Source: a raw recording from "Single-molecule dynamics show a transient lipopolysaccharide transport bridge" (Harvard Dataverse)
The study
The authors film single dye-labelled subunits (LptA to LptE) of the machine that carries lipopolysaccharide from the inner to the outer membrane of bacteria, inferred to be live Escherichia coli, and follow how they move or how long spots last.

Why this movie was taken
It is one of many recordings in an arabinose dose series (labels 0, 1, 5, 15, 30; concentrations unknown). This one is dose 1. Cells carry inducible LptC(G153R), a mutant with disrupted binding to LptA. Yellow to white: labelled LptC, anchored in the inner membrane; dye and tag unknown, and the record does not make clear which LptC copy is labelled. Blue: cell bodies from one inverted phase-contrast still taken about 22 s earlier, repeated in every frame, possibly offset. TIRF lights only the cell side next to the coverslip. 150 frames, 0.10 s apart, 0 to 15.2 s of a 51 s recording; no stimulus during it. "43min" in the file name is unexplained. Spot-rich 30.7 µm crop, 0.080 µm per pixel, smoothed, background subtracted, fixed contrast, no bleach or drift correction. Spots may bleach, blink, leave the lit zone or be dye on glass.

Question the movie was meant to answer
How do labelled LptC molecules behave in cells given this dose of arabinose to induce LptC(G153R)?

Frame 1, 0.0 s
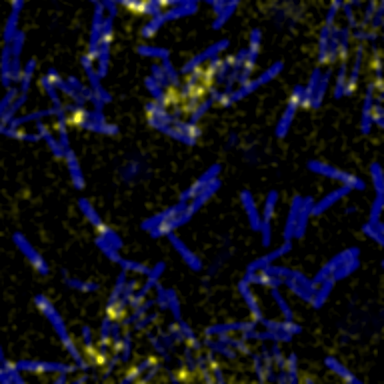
These rod-shaped cells, inferred to be E. coli, build lipopolysaccharide at the inner membrane and must move it across the aqueous periplasm to the cell surface. Known work gives the route: the ATP-driven LptB2FG transporter extracts each lipid and passes it to LptC, which is held in the inner membrane by a single helix. LptC hands it to LptA, whose stacked domains bridge to LptDE in the outer membrane. An LptC joined to such a bridge should be nearly immobile, because it is tied to both envelopes, whereas an unbridged LptC should diffuse in the inner membrane. G153R weakens the LptC–LptA contact, so induced mutant could occupy transporters without completing bridges, and labelled LptC reports how that alters its motion or persistence.

At the start, labelled LptC is sparse and uneven: many isolated rods carry one or a few faint spots, along their sides or near their ends, and others show none in the lit membrane. The crowded cell cluster holds much denser signal, and its brightest patches probably combine several molecules, or dye stuck to debris or glass, since some extend beyond the cell outlines. A single frame cannot separate bridged from free LptC; that requires following individual spots.

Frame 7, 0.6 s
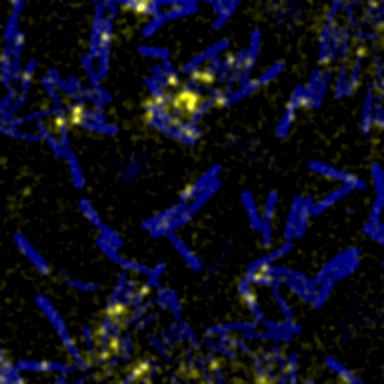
Labelled LptC appears as a mixture of short-lived or mobile molecules and others that stay put. In one slender cell of the chain, a spot holds still for about 0.2 s. A second then appears more than a micrometre further along the rod, and for one frame both are visible. The first then disappears, and the second lingers to about 0.5 s before fading. Because the two coexist, this is either two molecules or one that moved during an exposure. In the paired cells, a flank spot holds its position from about 0.3 s, while the bright pair in the left-hand group persists throughout.

The holding spots fit LptC tethered through a bridge, but stuck dye or aggregates would look the same. The vanishing ones fit unbridged LptC diffusing around the curved membrane out of the lit zone, though bleaching or blinking is equally possible. In the crowded cluster, bright points rearrange from frame to frame, so molecules there cannot be followed individually. Nothing yet attributes either behaviour to LptC(G153R).

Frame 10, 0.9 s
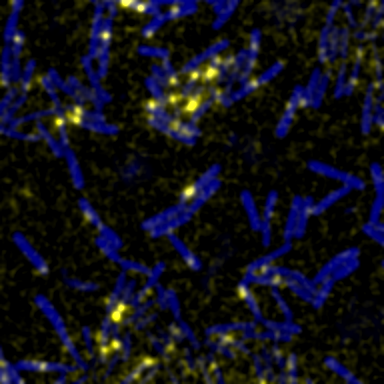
LptC molecules continue to divide between held and changing, and one spot now seems to do both. In the branching group of cells beyond the paired rods, labelled LptC lies elongated along a rod at 0.6 s. By 0.7 s a rounder spot sits about three-quarters of a micrometre nearer that rod's end, and it stays there to 0.9 s. That could be a diffusing LptC being captured, perhaps by LptA, or simply slowing at the cell end, but a second molecule appearing as the first vanished would look the same.

The flank spot in the paired cells has now held for about 0.6 s and is brighter at 0.9 s, so it has not bleached; the gain may be a second molecule or flicker. Elsewhere in that pair, another spot shows at 0.7 and 0.8 s, then is gone. In the crowded cluster, the central mass breaks up while a spot near its edge stays put, so held and changing LptC coexist even there. How much LptC(G153R) contributes to the changing fraction remains open.

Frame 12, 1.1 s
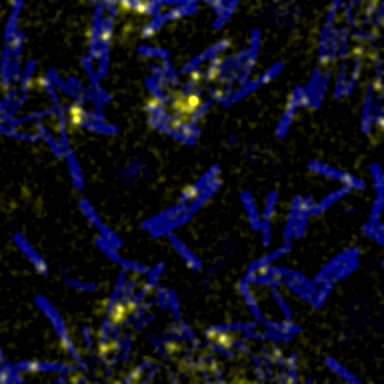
The LptC that seemed to settle near the rod's end in the branching group has now been lost from view: it is still bright at 0.9 s, absent at 1.0 s and has not returned by 1.1 s. Its stay of about 0.3 s weakens the capture reading. It fits a brief pause or short-lived contact better than a durable bridge, although a single-step loss is also how one dye bleaches or blinks.

The flank LptC in the paired cells stays in place, now for about 0.8 s, but dims and broadens, so its gain at 0.9 s was transient. In the left-hand group, the companion beside the persistent bright pair fades over two frames while the pair remains. A long slender cell shows new LptC at 1.0 s, fainter in the same place at 1.1 s; it probably diffused into the lit membrane or came out of a dark state. Held and transient LptC therefore still coexist, with no identifiable effect of G153R.

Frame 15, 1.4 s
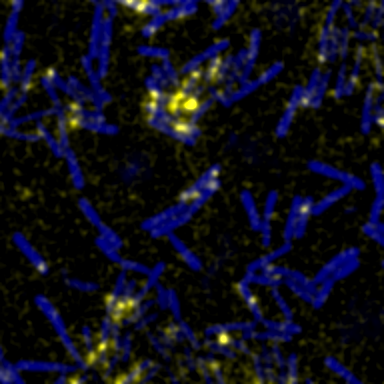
LptC in the branching group again goes from smeared to compact: it is drawn out along one descending rod at 1.2 s, then forms a round spot there at 1.3 and 1.4 s. A diffusing LptC that slows or is caught would do this, but two frames are too few to call it a bridge. A separate LptC at the branch point is visible to 1.2 s, then lost.

Longer-held LptC persists near the pole of an isolated cell and on the paired cells' flank, where it has now lasted about 1.1 s but spreads along the rod by 1.4 s. That weakens the idea of one firmly fixed molecule; probably a second LptC lies beside it, or it moves locally. More LptC also appears at that pair's end. The left-hand bright pair dims without vanishing, suggesting several dyes per spot, some bleaching, blinking or leaving. None of this isolates an effect of G153R.

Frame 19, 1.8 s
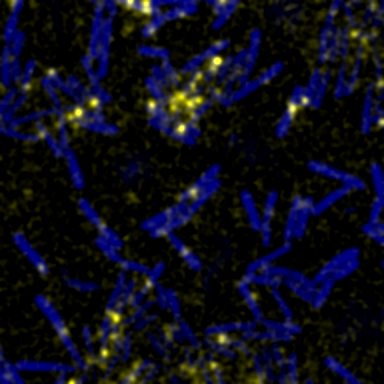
LptC in the left-hand group proves less fixed than I described: its bright pair collapses into one spot by 1.6 s, spreads and dims at 1.7 s, and by 1.8 s two bright spots lie apart in a new arrangement. Such local reshuffling suits several LptC molecules moving within the membrane better than two anchored bridges, though blinking among crowded dyes could contribute.

On the paired cells' flank, LptC tightens again into one compact spot, while the signal at that pair's end is lost by 1.6 s. The branching group's compact LptC also fades quickly, arguing against a durable bridge. LptC near the isolated cell's pole still holds, but a faint spot outside the cells holds too, so stuck dye remains a real alternative. New LptC appears at 1.7 s in the short cell below the pair, and brightens beside a held spot in an upper-right rod.

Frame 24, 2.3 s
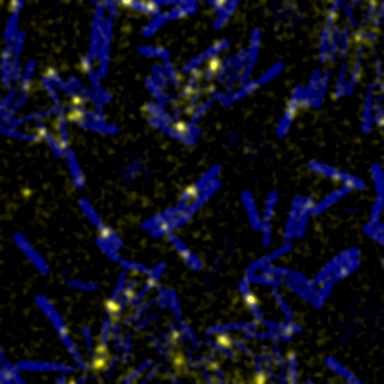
LptC molecules in the crowded cluster separate into two behaviours: its central mass thins steadily from 1.8 to 2.3 s, while bright spots at two of the cluster's edges stay almost in place. Unbridged LptC dispersing through the membrane could do this, as could bleaching; the mass has broken up and re-formed before, so this is not yet a lasting loss. The edge spots fit tethered LptC, clustered dyes or stuck dye.

LptC in the branching group appears at the branch point by 1.9 s, spreads down the adjoining rod, then is compact and bright there at 2.2 and 2.3 s. This third slowing-like episode suggests repeated brief confinement, though two molecules could mimic the travel. LptC also brightens in the slender chained cell at 2.1 to 2.2 s, within about 0.1 µm of where a spot sat during the first 0.2 s, then lies nearly half a micrometre along by 2.3 s. A stopping place used twice, or one dye returning from a dark state, would both do this.

The isolated cell's polar LptC is lost by 1.9 s, whereas the paired-cell flank spot, now about 2 s old, still broadens and tightens, which suits local motion or several molecules. None of this identifies G153R's contribution.

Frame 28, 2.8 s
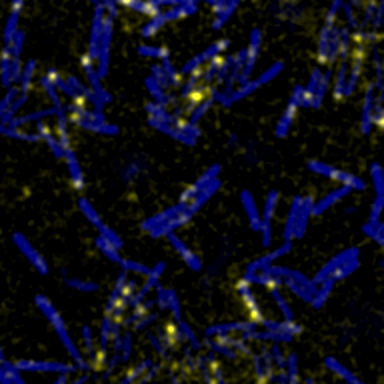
LptC is released from its stopping place in the branching group. The compact signal on the descending rod holds through 2.6 s, about 0.4 s in all, then elongates along the rod at 2.7 s. By 2.8 s signal lies both at the branch point and over a micrometre down the rod. Spreading both ways requires at least two molecules, and such a step in one or two frames is fast for a membrane protein, so new LptC probably lit up or arrived too. This suits short-lived confinement better than a durable bridge.

Other held LptC also loosens: the chained-cell spot fades out by 2.8 s, and the paired-cell flank spot breaks into a dim arc. Meanwhile LptC at the end of a neighbouring cell is held from 2.4 s. In the crowded cluster a bright central spot gathers while the edge spots dim, but the cluster's total signal stays at about half its 1.4 to 1.6 s level. The gathering is therefore redistribution or blinking within a reduced visible population, and bleaching remains possible. A new spot off the cells from 2.4 s keeps stuck dye a live alternative, and G153R's contribution remains unresolved.

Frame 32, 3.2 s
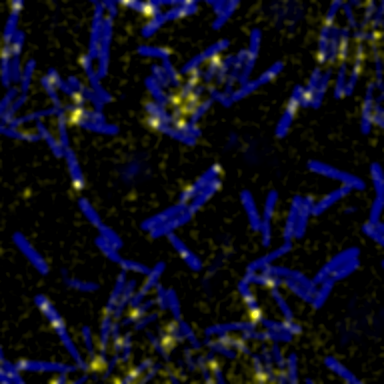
LptC in the branching group becomes confined at two places. A compact spot at the far end of the descending rod stays in place through 3.2 s, about 0.4 s so far, and another, where the rods meet the neighbouring broad cell, has held since 2.5 s. Signal at the top of the descending rod is gone by 3.0 s, while a third spot midway down dims only by 3.2 s. The end spot was already bright at 2.8 s, so travel from the rod's top cannot be claimed; that LptC may have diffused away or gone dark.

LptC at the tip of the chained cell is among the steadiest, holding for about 0.8 s, as expected of a bridged molecule or stuck dye. In the crowded cluster, the central bright spot breaks into several by 3.1 s, while diffuse signal at one edge tightens into a spot and another edge spot, in place since about 1 s, stays put. Its total signal recovers only slightly, so local redistribution plus blinking fits, without excluding some loss. LptC newly appears in a long isolated cell from 3.1 s and at the paired cells' end at 3.2 s, so the visible population keeps being replenished. G153R's contribution is still unresolved.

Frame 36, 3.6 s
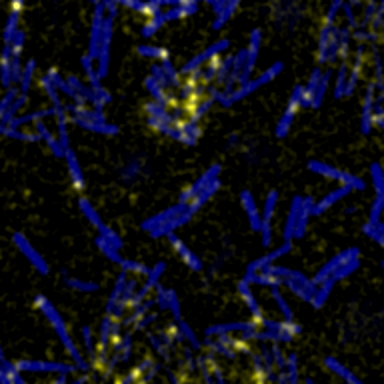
LptC in the left-hand group shows that loss from view need not be permanent. Its bright patch shrinks at 3.3 s and nearly vanishes at 3.4 s; a compact spot then appears at its edge for the single frame at 3.5 s and is gone at 3.6 s. Blinking, brief capture or a newly arrived molecule could each explain that return. In the short cell below the pair, LptC is likewise lost at 3.4 s, then two spots appear by 3.5 s.

The paired cells lose their end spots at 3.3 s as flank signal spreads across both rods, then fades. The gap, nearly 3 µm, is too far for membrane diffusion in 0.1 s, so these are probably different molecules.

LptC at the chained-cell tip still holds after about 1.2 s. The branching group's end spot also stays for about 0.8 s; it weakens by some 40% at 3.4 to 3.5 s but has largely recovered at 3.6 s, which fits blinking or exchange between molecules better than loss of dyes for good. Both remain compatible with bridging, but G153R's contribution is still unresolved.

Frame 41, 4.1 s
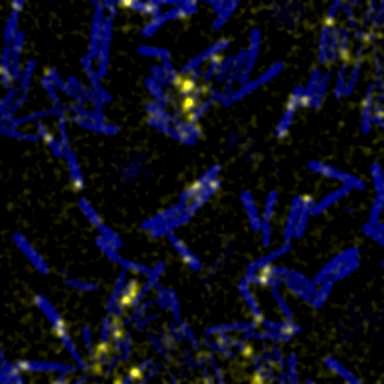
LptC at the chained-cell tip remains a good candidate for a tethered molecule: it has now held for about 1.7 s at near-constant brightness and to within about 0.1 µm. The crowded cluster had a longer case, an edge spot that stayed almost in place for nearly 3 s before vanishing by 4.0 s. The branching group's end spot rebounds to its earlier brightness by 3.9 s before fading to a remnant at 4.1 s, as blinking or exchange of molecules would produce.

Elsewhere residence is brief. In a lower-left isolated cell, polar LptC is lost at 3.7 s as diffuse signal reappears mid-cell, where a spot had sat until 3.5 s; it becomes compact there from 3.9 to 4.1 s. The pole lies over 2 µm away, too far to diffuse in 0.1 s, so this is probably another molecule slowing, or the mid-cell one lighting up again. In the left-hand tangle, a compact spot at 3.7 s becomes two nearby by 3.9 s, then is gone. In the crowded cluster, remaining LptC concentrates into two bright central spots. G153R's contribution remains unresolved.

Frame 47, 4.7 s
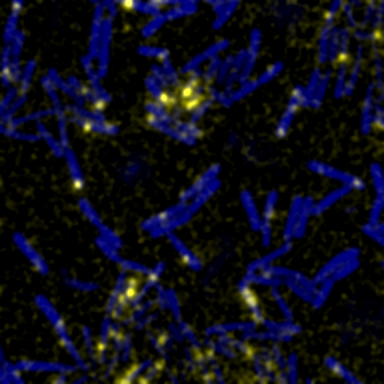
LptC in the left-hand tangle becomes briefly confined at three neighbouring sites. One compact spot forms on a rod at 4.3 s and stays almost in place through 4.7 s. Two more sharpen along the rod below by 4.5 s, but the one at its tip is already fading by 4.7 s. Several molecules probably slowed or entered the lit membrane independently; recovery from dark states could look the same. The chained-cell tip remains the contrast, having held for about 2.3 s, as a bridge or stuck dye would.

In the branching group, branch-point LptC fades by 4.5 s, then a bright streak develops along the descending rod at 4.6 to 4.7 s. It lies about 2 µm away, so newly visible molecules are likelier than one that travelled. The crowded cluster's two central spots spread, then regroup from 4.4 s as another spot holds at one side, again favouring local rearrangement over net loss. None of this isolates G153R.

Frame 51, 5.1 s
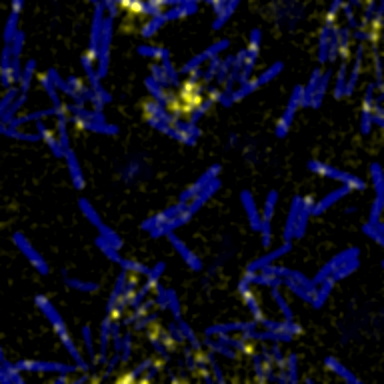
LptC at the chained-cell tip, a strong candidate for a tethered molecule, is now lost: still bright at 4.8 s, it dims at 4.9 s and is gone by 5.0 s, after about 2.5 s in place. No spot moves away along the rod, so this looks more like bleaching, a dark state or departure from the lit zone than visible release. A single dye switching off partway through the 4.9 s exposure would give that intermediate brightness. The loss therefore sets only a minimum residence time for a bridge. It does not rule out stuck dye either: a fainter spot on bare glass held as still for about 4 s before it too was lost.

Elsewhere turnover is faster. In the left-hand tangle, one of the confined LptC spots fades by 4.8 s while another dims, then partly recovers by 5.1 s. LptC appears on a rod just above at 4.9 s and stays through 5.1 s. The branching group's streak tightens at 4.8 s, then largely disperses, again arguing for brief confinement. G153R's share remains unresolved.

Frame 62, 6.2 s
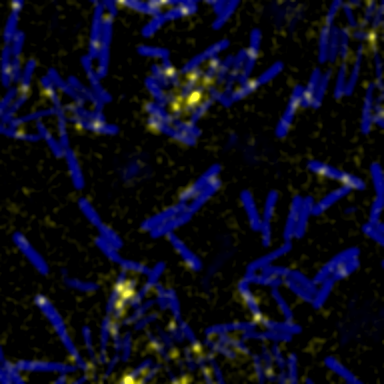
Labelled LptC shows held and mobile behaviour within single cells, so the difference need not lie between cells. On the upper arm of the V-shaped pair, one LptC spot stays in place from 5.1 to 6.2 s, while another near the hinge dims at 5.3 s, recovers, then shifts inward by about half a micrometre and spreads by 6.2 s. A bridged and an unbridged LptC would look like this, though stuck dye and a newly lit neighbour remain possible. In the lower-left isolated cell, polar LptC also holds, while the mid-cell LptC peaks at 5.8 s and is lost by 6.2 s.

Confinement elsewhere is brief: flank LptC in the paired cells is compact at 5.7 to 5.8 s, then smears along the rod, as if released. In the branching group, LptC returns to the descending rod's far end by 6.0 s, suggesting a favoured site or recovery of the same dye. The crowded cluster narrows to one dominant spot, then others reappear. G153R's contribution stays unresolved.

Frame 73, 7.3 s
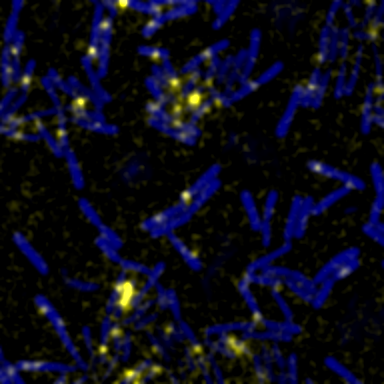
LptC in the left-hand tangle shows another intermediate residence. A spot low in the group brightens but stays in place from 6.2 to 6.9 s, then is gone by 7.1 s with no visible trail. LptC becomes bright more than 2 µm away in the same tangle at 7.3 s, more likely a different molecule than a traveller. A transient bridge or a bleached single dye would both give such an abrupt loss.

Longer holding continues elsewhere. The crowded cluster's dominant spot has kept its place from 5.9 to 7.3 s while signal around it rearranges. LptC on the V-shaped pair's upper arm stays within about 0.1 µm until near 7.0 s, then lies about half a micrometre nearer the tip by 7.3 s, as release or replacement after a hold of over 2 s would look. Polar LptC in the lower-left isolated cell also shifts inward. In the dense patch below the chained cells, LptC brightens strongly into an elongated mass, by arrival or recovery of dark dyes.

Paired-cell flank LptC is compact at 6.6 to 6.7 s, nearly lost at 6.9 s, smeared at 7.1 s and compact again at 7.3 s, suggesting repeated capture at a favoured site, or blinking. G153R's contribution remains unresolved.

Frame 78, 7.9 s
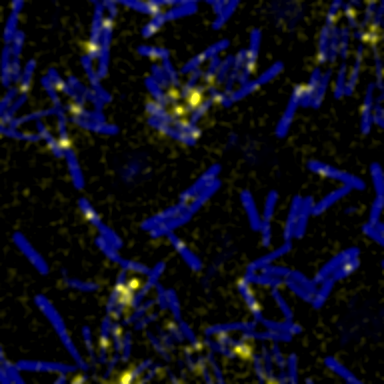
LptC in the dense patch below the chained cells resolves into a held component: the elongated mass breaks up at 7.4 s, then a compact bright spot appears at its edge at 7.5 s and stays almost in place through 7.9 s while the dimmer signal beside it rearranges. A tethered LptC among mobile ones would look like this, as would several clustered dyes. The crowded cluster's dominant spot, fixed for about 2 s now, shows the same contrast with its changing neighbours.

LptC on the V-shaped pair's upper arm is back by 7.9 s within about 0.1 µm of where it sat until 7.0 s. A fixed stopping place that is left and refilled, or two molecules alternately visible, fits this better than free wandering. Polar LptC in the lower-left isolated cell fades out, and the paired-cell flank site nearly empties by 7.8 s.

In the broad bent cell, smeared LptC becomes compact near one end at 7.8 to 7.9 s, consistent with slowing or capture. The short cell loses its distal spot at 7.4 s; LptC seen nearer the pair from 7.7 s is probably another molecule. G153R's contribution remains unresolved.

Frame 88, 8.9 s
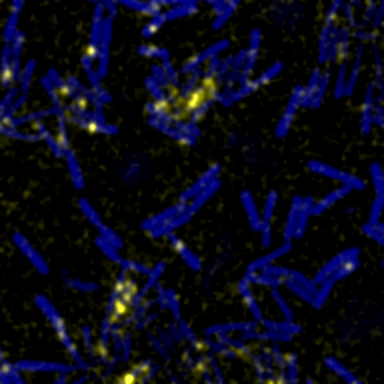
LptC continues to be exchanged around a few places where it stays put. On the short cell below the pair, an LptC spot keeps nearly the same position from 7.9 to 8.9 s while its brightness varies. LptC near one end of the broad bent cell does likewise, now for about 1.1 s, which makes slowing or capture there more plausible than a passing molecule. A bright spot on the rods at upper left also holds. The longest cases lie in crowded regions: the cluster's central spot has kept its place for about 3 s, and a spot on one side of the dense patch for over 3 s. All fit tethered LptC, though clustered dyes, stuck dye or replacement at one site could do the same.

In the dense patch, the edge spot I called held persists to 8.2 s, blurs into the mass, then reappears near its old position at 8.7 s and dims by 8.9 s, so the site outlasts continuous visibility. The neighbouring signal extends, then breaks into several spots, suggesting local redistribution plus blinking.

LptC on the V-shaped pair's upper arm fades by 8.4 s, just as two separate signals appear in the lower-left isolated cell. G153R's contribution remains unresolved.

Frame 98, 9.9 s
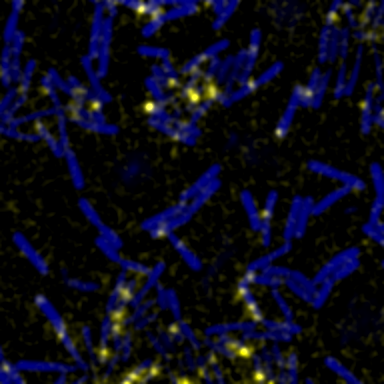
Held LptC turns over at different rates, and places where it stops can refill. The spot on the upper-left rods stays fixed through 9.7 s and is gone at 9.9 s with no trail, while LptC on the broad bent cell has vanished by 9.1 s. A spot on one side of the dense patch also ends at 9.9 s, after more than 4 s almost motionless. Bleaching, a dark state or departure could end any of these, so their residences are only minimum bridge lifetimes. The crowded cluster's central spot outlasts them, still in place after 4 s.

In the left-hand tangle, the lowest spot fades between 9.1 and 9.4 s, returns to the same place at 9.6 s, then is lost again by 9.9 s. Blinking of one tethered molecule explains this simply, but recapture or replacement there would too. LptC at the crowded cluster's edge brightens from 9.4 s, blurs at 9.7 s and is compact again at 9.9 s, as local motion or several molecules would produce.

The branching group's descending rod carries several spots by 9.6 to 9.9 s, too many for one wandering LptC. New LptC also holds near the end of an upper-right rod from 9.4 s. G153R's contribution remains unresolved.

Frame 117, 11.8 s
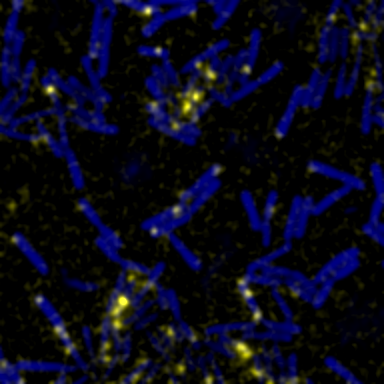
LptC empties from and returns to preferred stopping places over about a second. On the upper-left rods, where the spot vanished by 9.9 s, LptC is back at almost the same place from 10.3 to 11.2 s. In the branching group, labelled LptC along the descending rod spreads into a streak at 10.2 s, thins to a trace by 11.2 to 11.5 s, then forms several spots at 11.8 s, one back near the rod's far end. At the crowded cluster's edge, the bright LptC is gone by 10.2 s and signal returns close by at 11.2 to 11.5 s. Recapture or replacement at such sites fits, but recovery from dark states would look the same; either argues against permanent bleaching of all dyes there.

Longer residence starts elsewhere: LptC at the paired cells' tip and on the upper left-hand tangle is in place at each sampled time from 10.8 to 11.8 s, as tethered molecules or stuck dye would be. The crowded cluster's central spot has now been in place for nearly 6 s. The tangle's former bright spot fades by 11.2 s. G153R's contribution remains unresolved.

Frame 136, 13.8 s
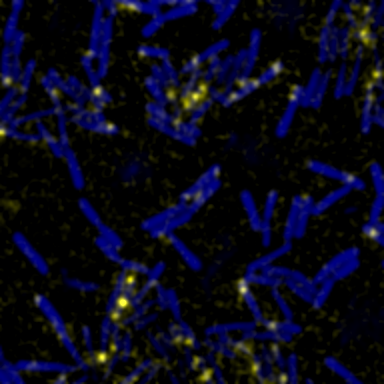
Labelled LptC in the dense patch below the chained cells gives a longer-held case. One bright spot is present at every sampled time from 11.8 to 13.8 s, shifting by no more than about 0.3 µm, while LptC over a micrometre away flares at 12.1 s, dims and partly returns by 13.8 s. The steady spot fits bridge-tethered LptC, though crowded dyes or dye on glass would also persist; so does the crowded cluster's central spot, now in place for almost 8 s.

In the lower-left isolated cell, LptC is drawn out along the rod at 12.1 to 12.4 s, compact there from 12.9 to 13.5 s, and gone at 13.8 s. Slowing or capture followed by release would do this, as would replacement then bleaching. LptC at the tip of a rod beside the crowded cluster also lasts, from 12.5 s, and is dimmer by 13.8 s.

The two longer residences I flagged at 11.8 s end: the paired-cell tip fades by 12.1 s and the upper-tangle spot by 12.9 s. In the branching group, signal shifts from the descending rod to the branch point, probably by replacement. G153R's contribution remains unresolved.

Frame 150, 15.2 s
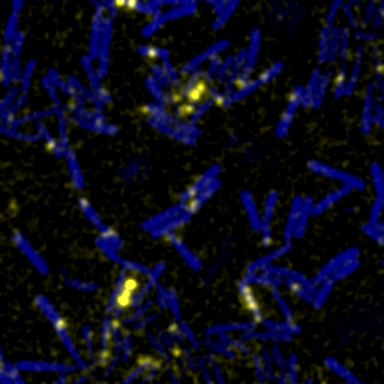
LptC in the dense patch below the chained cells becomes more concentrated at two sites about 1.8 µm apart. One roughly doubles in signal between 13.8 and 14.2 s and the other brightens more modestly; both then stay almost still and about level to 15.2 s. One bridge-tethered molecule would not brighten this way, so extra LptC probably gathers there or dark dyes recover, and a single-tether reading of this patch now looks too simple. The crowded cluster's central spot is the longest-held of all, present since 5.9 s. It is as motionless as dye on bare glass, so it could be a bridge, a static cluster or stuck dye.

Elsewhere LptC is more mobile or quickly replaced. In the branching group, the branch-point signal gives way by 14.3 s to a compact spot about 1.5 µm down the rod, probably another molecule given the speed, and the signal spreads into a string of spots by 15.2 s. Mid-cell LptC in the lower-left isolated cell reappears compact at 14.5 s and stays through 15.2 s, fitting recapture, replacement or blinking.

Over these 15 s, LptC includes held and changing populations, with stopping places that refill. Separating G153R's effect needs tracked residence times compared across arabinose doses.

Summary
LptC sits in the inner membrane, takes lipopolysaccharide from the LptB2FG transporter and passes it to LptA, whose domains bridge to LptDE in the outer membrane. Known work predicts that bridged LptC is nearly immobile and unbridged LptC diffuses. Here, labelled LptC showed both held and changing signals throughout 15.2 s. Most spots stayed under 0.5 s, as at the branching group's confined sites (0.7 to 0.9 s and 2.2 to 2.6 s). Others lasted longer: the chained-cell tip held LptC for about 2.5 s until an abrupt loss near 5.0 s, the V-shaped pair's upper arm for over 2 s, one dense-patch spot from 5.5 to 9.8 s, and the crowded cluster's central spot from 5.9 s to the end. Several sites emptied and refilled, including the upper-left rods (lost at 9.9 s, back from 10.3 s), the tangle's low spot (9.1 to 9.9 s) and the branching rod (10.2 to 11.8 s). The number of visible spots fell by under a fifth, so losses were largely offset by arrival or recovery from dark states.

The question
At this dose, labelled LptC is mixed: some spots stay for a second or more, while many spread, shift or vanish within a few frames. Held signal is cleanest at the chained-cell tip (2.4 to 4.9 s) and longest in the crowded cluster (5.9 to 15.2 s); change is clearest in the branching group (2.6 to 2.8 s and 14.3 to 15.2 s). This partly answers the question. It does not show which spots are bridged: spots on bare glass held as still for about 4 s, and bleaching, blinking and replacement remain possible, so observed durations are not bridge lifetimes. Nor does it show what LptC(G153R) does. Two recordings without arabinose contain the same mixture, and spot durations across them, a repeat at dose 1 and single recordings at doses 5 and 15 gave no dose trend that survived changes in how spots were linked. The labelled copy is also unclear. Tracked residence times and bleaching controls across doses are needed.

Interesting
First, LptC returned to particular places, notably the branching group's descending rod (2.8 to 4.1, 6.0, 7.9 and 11.8 s) and the upper-left rods (7.8 to 9.7 and 10.3 to 11.2 s). These could be favoured transport sites, but blinking or membrane geometry may explain them. I am moderately sure of recurrence and unsure of its cause. Mapping localisations over the full recording, with LptD in a second channel, would test this.

Second, the longest-held LptC lay in crowded regions: the cluster's central spot, and two dense-patch sites 1.8 µm apart that brightened by 14.2 s. Local clustering is possible; dye aggregates are equally plausible, because these sites lie poorly within cell outlines. Counting bleaching steps, and imaging unlabelled-tag and dye-only controls with matched phase images, would distinguish them.

Third, LptC was uneven among cells: the broad bent cell was often empty while the branching group was usually occupied. Expression, labelling or membrane contact with the coverslip could differ. I am fairly sure of the unevenness only. Measuring total tag per cell and LptC(G153R) expression would separate these.

